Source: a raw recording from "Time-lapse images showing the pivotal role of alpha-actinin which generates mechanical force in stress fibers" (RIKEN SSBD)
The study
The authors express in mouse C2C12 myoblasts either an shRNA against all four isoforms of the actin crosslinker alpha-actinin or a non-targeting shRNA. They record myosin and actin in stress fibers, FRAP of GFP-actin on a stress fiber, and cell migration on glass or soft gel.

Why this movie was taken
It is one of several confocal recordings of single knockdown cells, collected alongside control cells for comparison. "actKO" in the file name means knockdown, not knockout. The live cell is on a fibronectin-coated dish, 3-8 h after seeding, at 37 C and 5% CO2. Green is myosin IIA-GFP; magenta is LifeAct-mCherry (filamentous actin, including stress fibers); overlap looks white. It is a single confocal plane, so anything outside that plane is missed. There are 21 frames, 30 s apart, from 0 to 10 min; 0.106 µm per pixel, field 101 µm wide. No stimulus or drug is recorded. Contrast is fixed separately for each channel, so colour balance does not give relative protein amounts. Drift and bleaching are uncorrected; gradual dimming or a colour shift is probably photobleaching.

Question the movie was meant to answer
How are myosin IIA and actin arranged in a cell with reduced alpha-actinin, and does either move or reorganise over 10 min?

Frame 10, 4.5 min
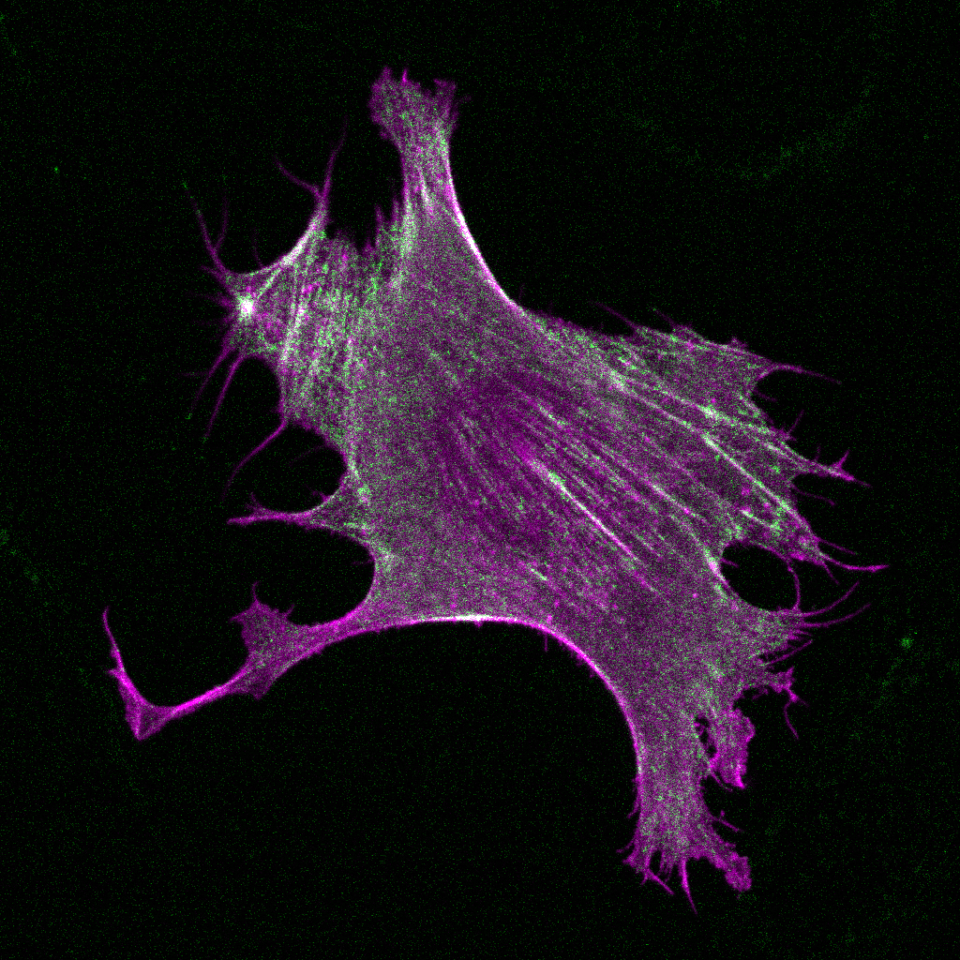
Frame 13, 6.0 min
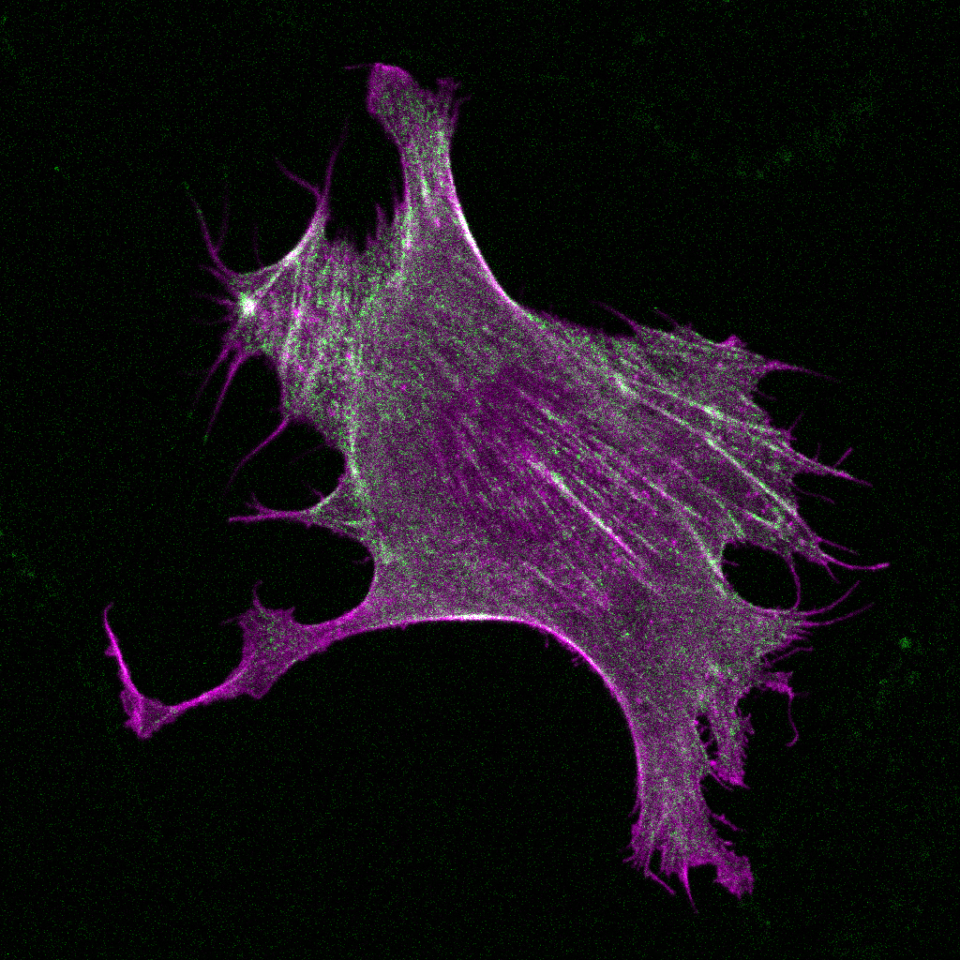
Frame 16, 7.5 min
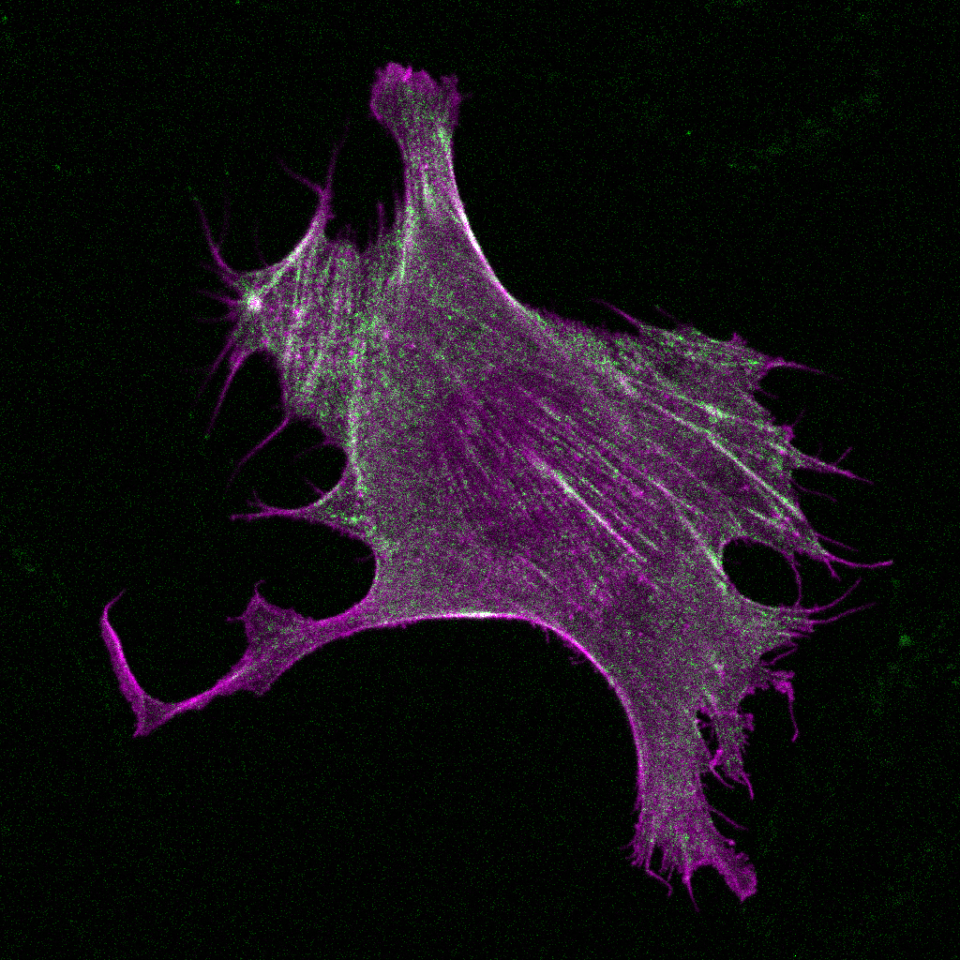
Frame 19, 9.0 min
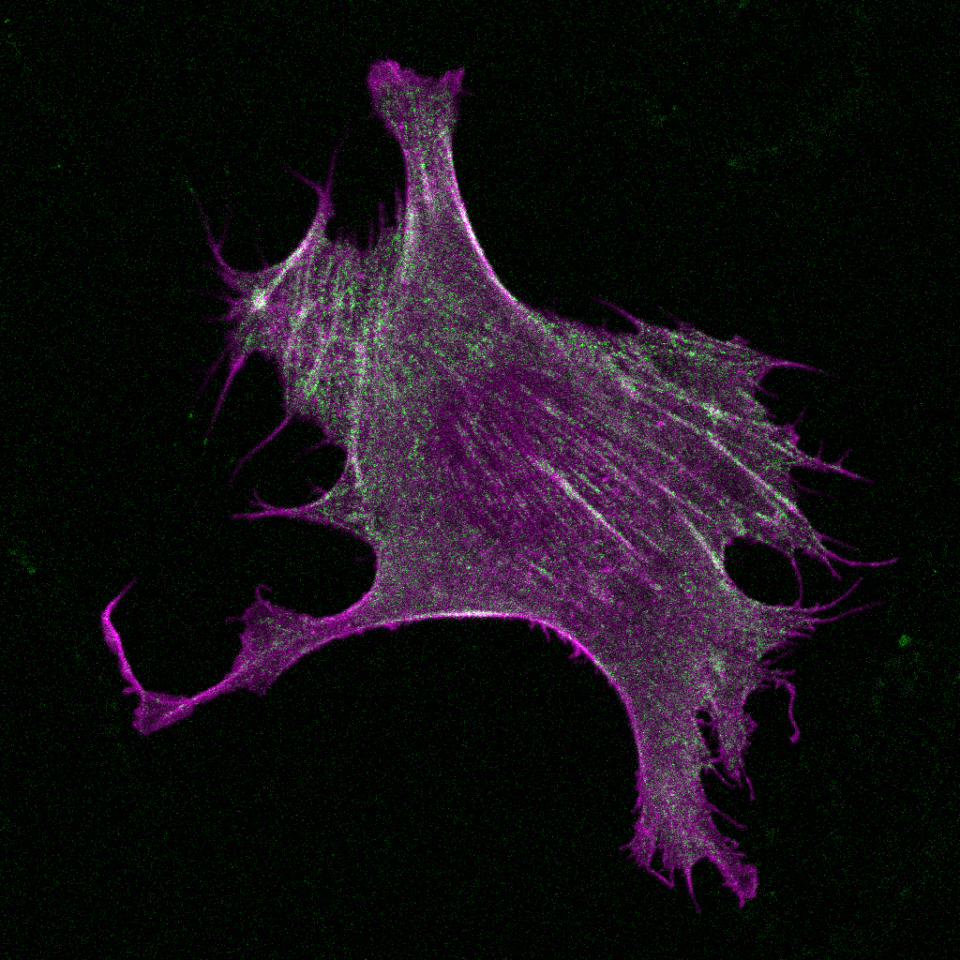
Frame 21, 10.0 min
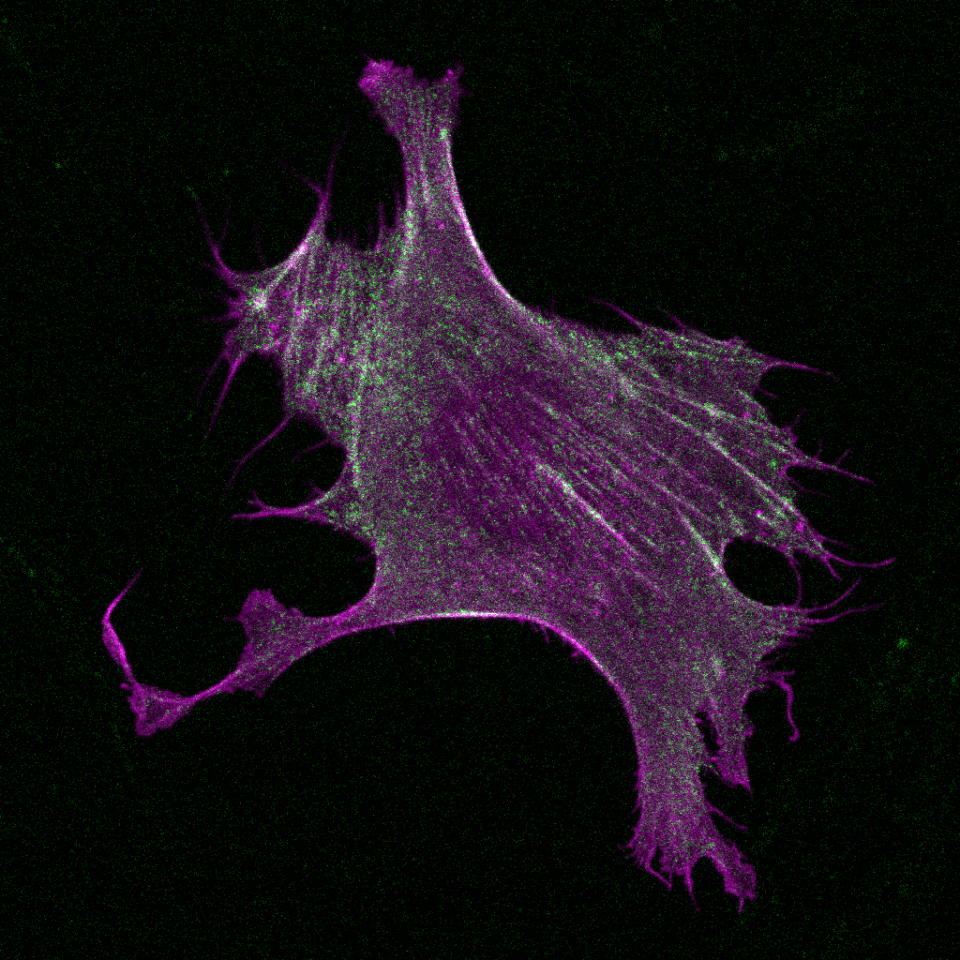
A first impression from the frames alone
A long myosin-actin line becomes visible within about two minutes and spans the root of a lobe. Seen: at first there is mainly a short myosin segment beside the concavity. Between roughly 4.5 and 6.0 min a nearly continuous line links it to the bundle at the base of the upper extension, and it remains to the end. Inference: existing fragments may be joining end to end into a tension cable across the lobe's root, in effect separating the lobe from the cell body. New bundle assembly would be notable with reduced alpha-actinin and might use another crosslinker or myosin itself. A buried bundle entering the confocal plane is the main alternative.

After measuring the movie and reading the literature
A faint bundle sharpens across a retracting lobe
In one muscle precursor cell with reduced alpha-actinin, a faint actin and myosin bundle at the root of a slowly retracting lobe strengthens over several minutes into one line about 16 micrometres long, although it never clearly connects with the bundle in the upper extension and how it forms is untested.

First, what fails or cannot be tested. The link to the upper extension is not supported: below the upper bundle, actin is no more continuous at the end than at the start. Strand merging was tested and not seen: the number of actin strands across the line does not fall. Height, tension and adhesion cannot be tested in one plane without markers. The likely source paper could not be opened.

What is seen, once in one cell, is an actin and myosin IIA line strengthening at the root of the left lobe. At the start, short actin strands lie across the root and a bundle runs along the side concavity. Over about 10 um between them, actin becomes contiguous from 4.5 to 6 min: rows with a ridge above featureless cell body go from about half to 0.96-1.0. Myosin follows more slowly, reaching 0.96 at 10 min. The final line is about 16 um long.

It is not bleaching or noise. At 4 of 5 positions along it, 0 of 158 late-selected and at most 1 of 142 early-selected ridges elsewhere in the cell gain as much in both channels; the uppermost position is unexceptional. Other ridges have no typical change and sharpness is steady, against a general focus shift. A local tilt of the bundle could still produce part of the effect.

My explanation, about 60%, is maturation of a pre-existing faint bundle while the lobe retracts. The lobe margin recedes and its focus moves inward, the upper line drifts about 1.6 um inward, and a stretch visible throughout gains 60% in actin amplitude with no net change in width. Lobe-side myosin falls as the line gains, as redistribution or thinning would give; lobe-side actin does not clearly fall. Joining, tension and mechanical separation remain inference.

The other movies do not make it a knockdown effect. With a scan that recovers this line, one of five others shows an extended gain, a perinuclear rim in a knockdown cell with losses beside it; two of two controls show none. A looser scan flagged short gains in both controls. Six cells are too few.

The nearest paper I opened, PMC3396643, describes arcs forming at concave edges within minutes, moving inward and thickening in fibroblasts, with alpha-actinin undetectable along the length of apparently normal stress fibers at 15 min. PMC4714978 describes arc fusion during inward flow. What is left as new is only the setting: one myoblast with reduced alpha-actinin and a retracting lobe. Interest is modest.

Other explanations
1. Existing bundle entering the plane, or local tilt as the lobe thins: about 28%. For: single plane; actin width at y 400-440 narrows from about 1.3-1.4 um (f4-12) to 0.8 um; lobe-side myosin falls, as thinning would also give. Against: other ridges have median change about 0 and sharpness is stable; the always-visible segment gains amplitude without net narrowing. Not excluded.
2. De novo assembly from cortical meshwork: about 8%. For: little ridge at y 380-430 at first. Against: strands at both ends from the start; actin continuity precedes myosin continuity.
3. Noise, bleaching or contrast: about 2%. Against: the in-cell null in both channels.
4. Knockdown-specific assembly with another crosslinker: about 2% as a demonstrated cause; not testable. The cells with extended gains are 2 of 4 knockdown and 0 of 2 control, too few, different in geometry, and residual alpha-actinin in this cell is unknown.

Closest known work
NEAREST, PMC3396643 (passages opened). Same: bundles form as arcs along concave edges within about 3-5 min, then move inward, thicken and straighten, while myosin puncta form more distinct lines; alpha-actinin was undetectable along the length of apparently normal stress fibers at 15 min. Differs: REF52 fibroblasts recovering from blebbistatin; no knockdown, no lobe root. Left as new: only the setting, one steady-state myoblast with reduced alpha-actinin.
PMC4714978 (passages opened). Same: thin arcs flow inward and fuse into a thicker myosin bundle. Differs: U2OS lamella, alpha-actinin present; fusion seen there, not seen here.
PMC7877910 (passages opened; a later search of it for alpha-actinin depletion matched nothing). Same: bundles arising with myosin IIA. Differs: mostly under the nucleus, no precursor, myosin pulses.
PMC11347286 (passages opened). Same cell line and knockdown; flow, stiffness and force, no bundle assembly in the passages read.
PMC9958379 (likely source; could not be opened).
PMC7109629 (not opened; abstract only): arc fusion with myosin stacks.

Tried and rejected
- Strict early/late ridge detector: found only doubled segments of 3.3 and 2.0 um here; relaxed and run both ways in a check, where losses were as frequent as gains in most movies.
- Ridge-change null in a check failed its positive control: line sites near the edge were eroded away and cell-edge flanks contaminated the baseline. Discarded; replaced by a check with fixed line sites, which were hand-placed on the late line. The 16-frame-apart null is both late- and early-selected to offset that selection.
- First cross-movie count also missed the known line, so its zeros were discarded. A check, with orientation search and denser sites, finds it and is the one used.
- Box intensity rejected: neighbouring control boxes rise too under that normalisation.
- Myosin widths are unstable (377-2229 nm); only actin widths are used, and those at y 345-395 also scatter (643-2015 nm). At y 400-440 the first actin width (889 nm, amplitude 0.21) is close to the last, so narrowing is not monotonic.
- Strand merging tested and not seen.
- Global refocusing, splice and saturation rejected.
- The record was read together with an early pixel check, so source reading was not strictly last.

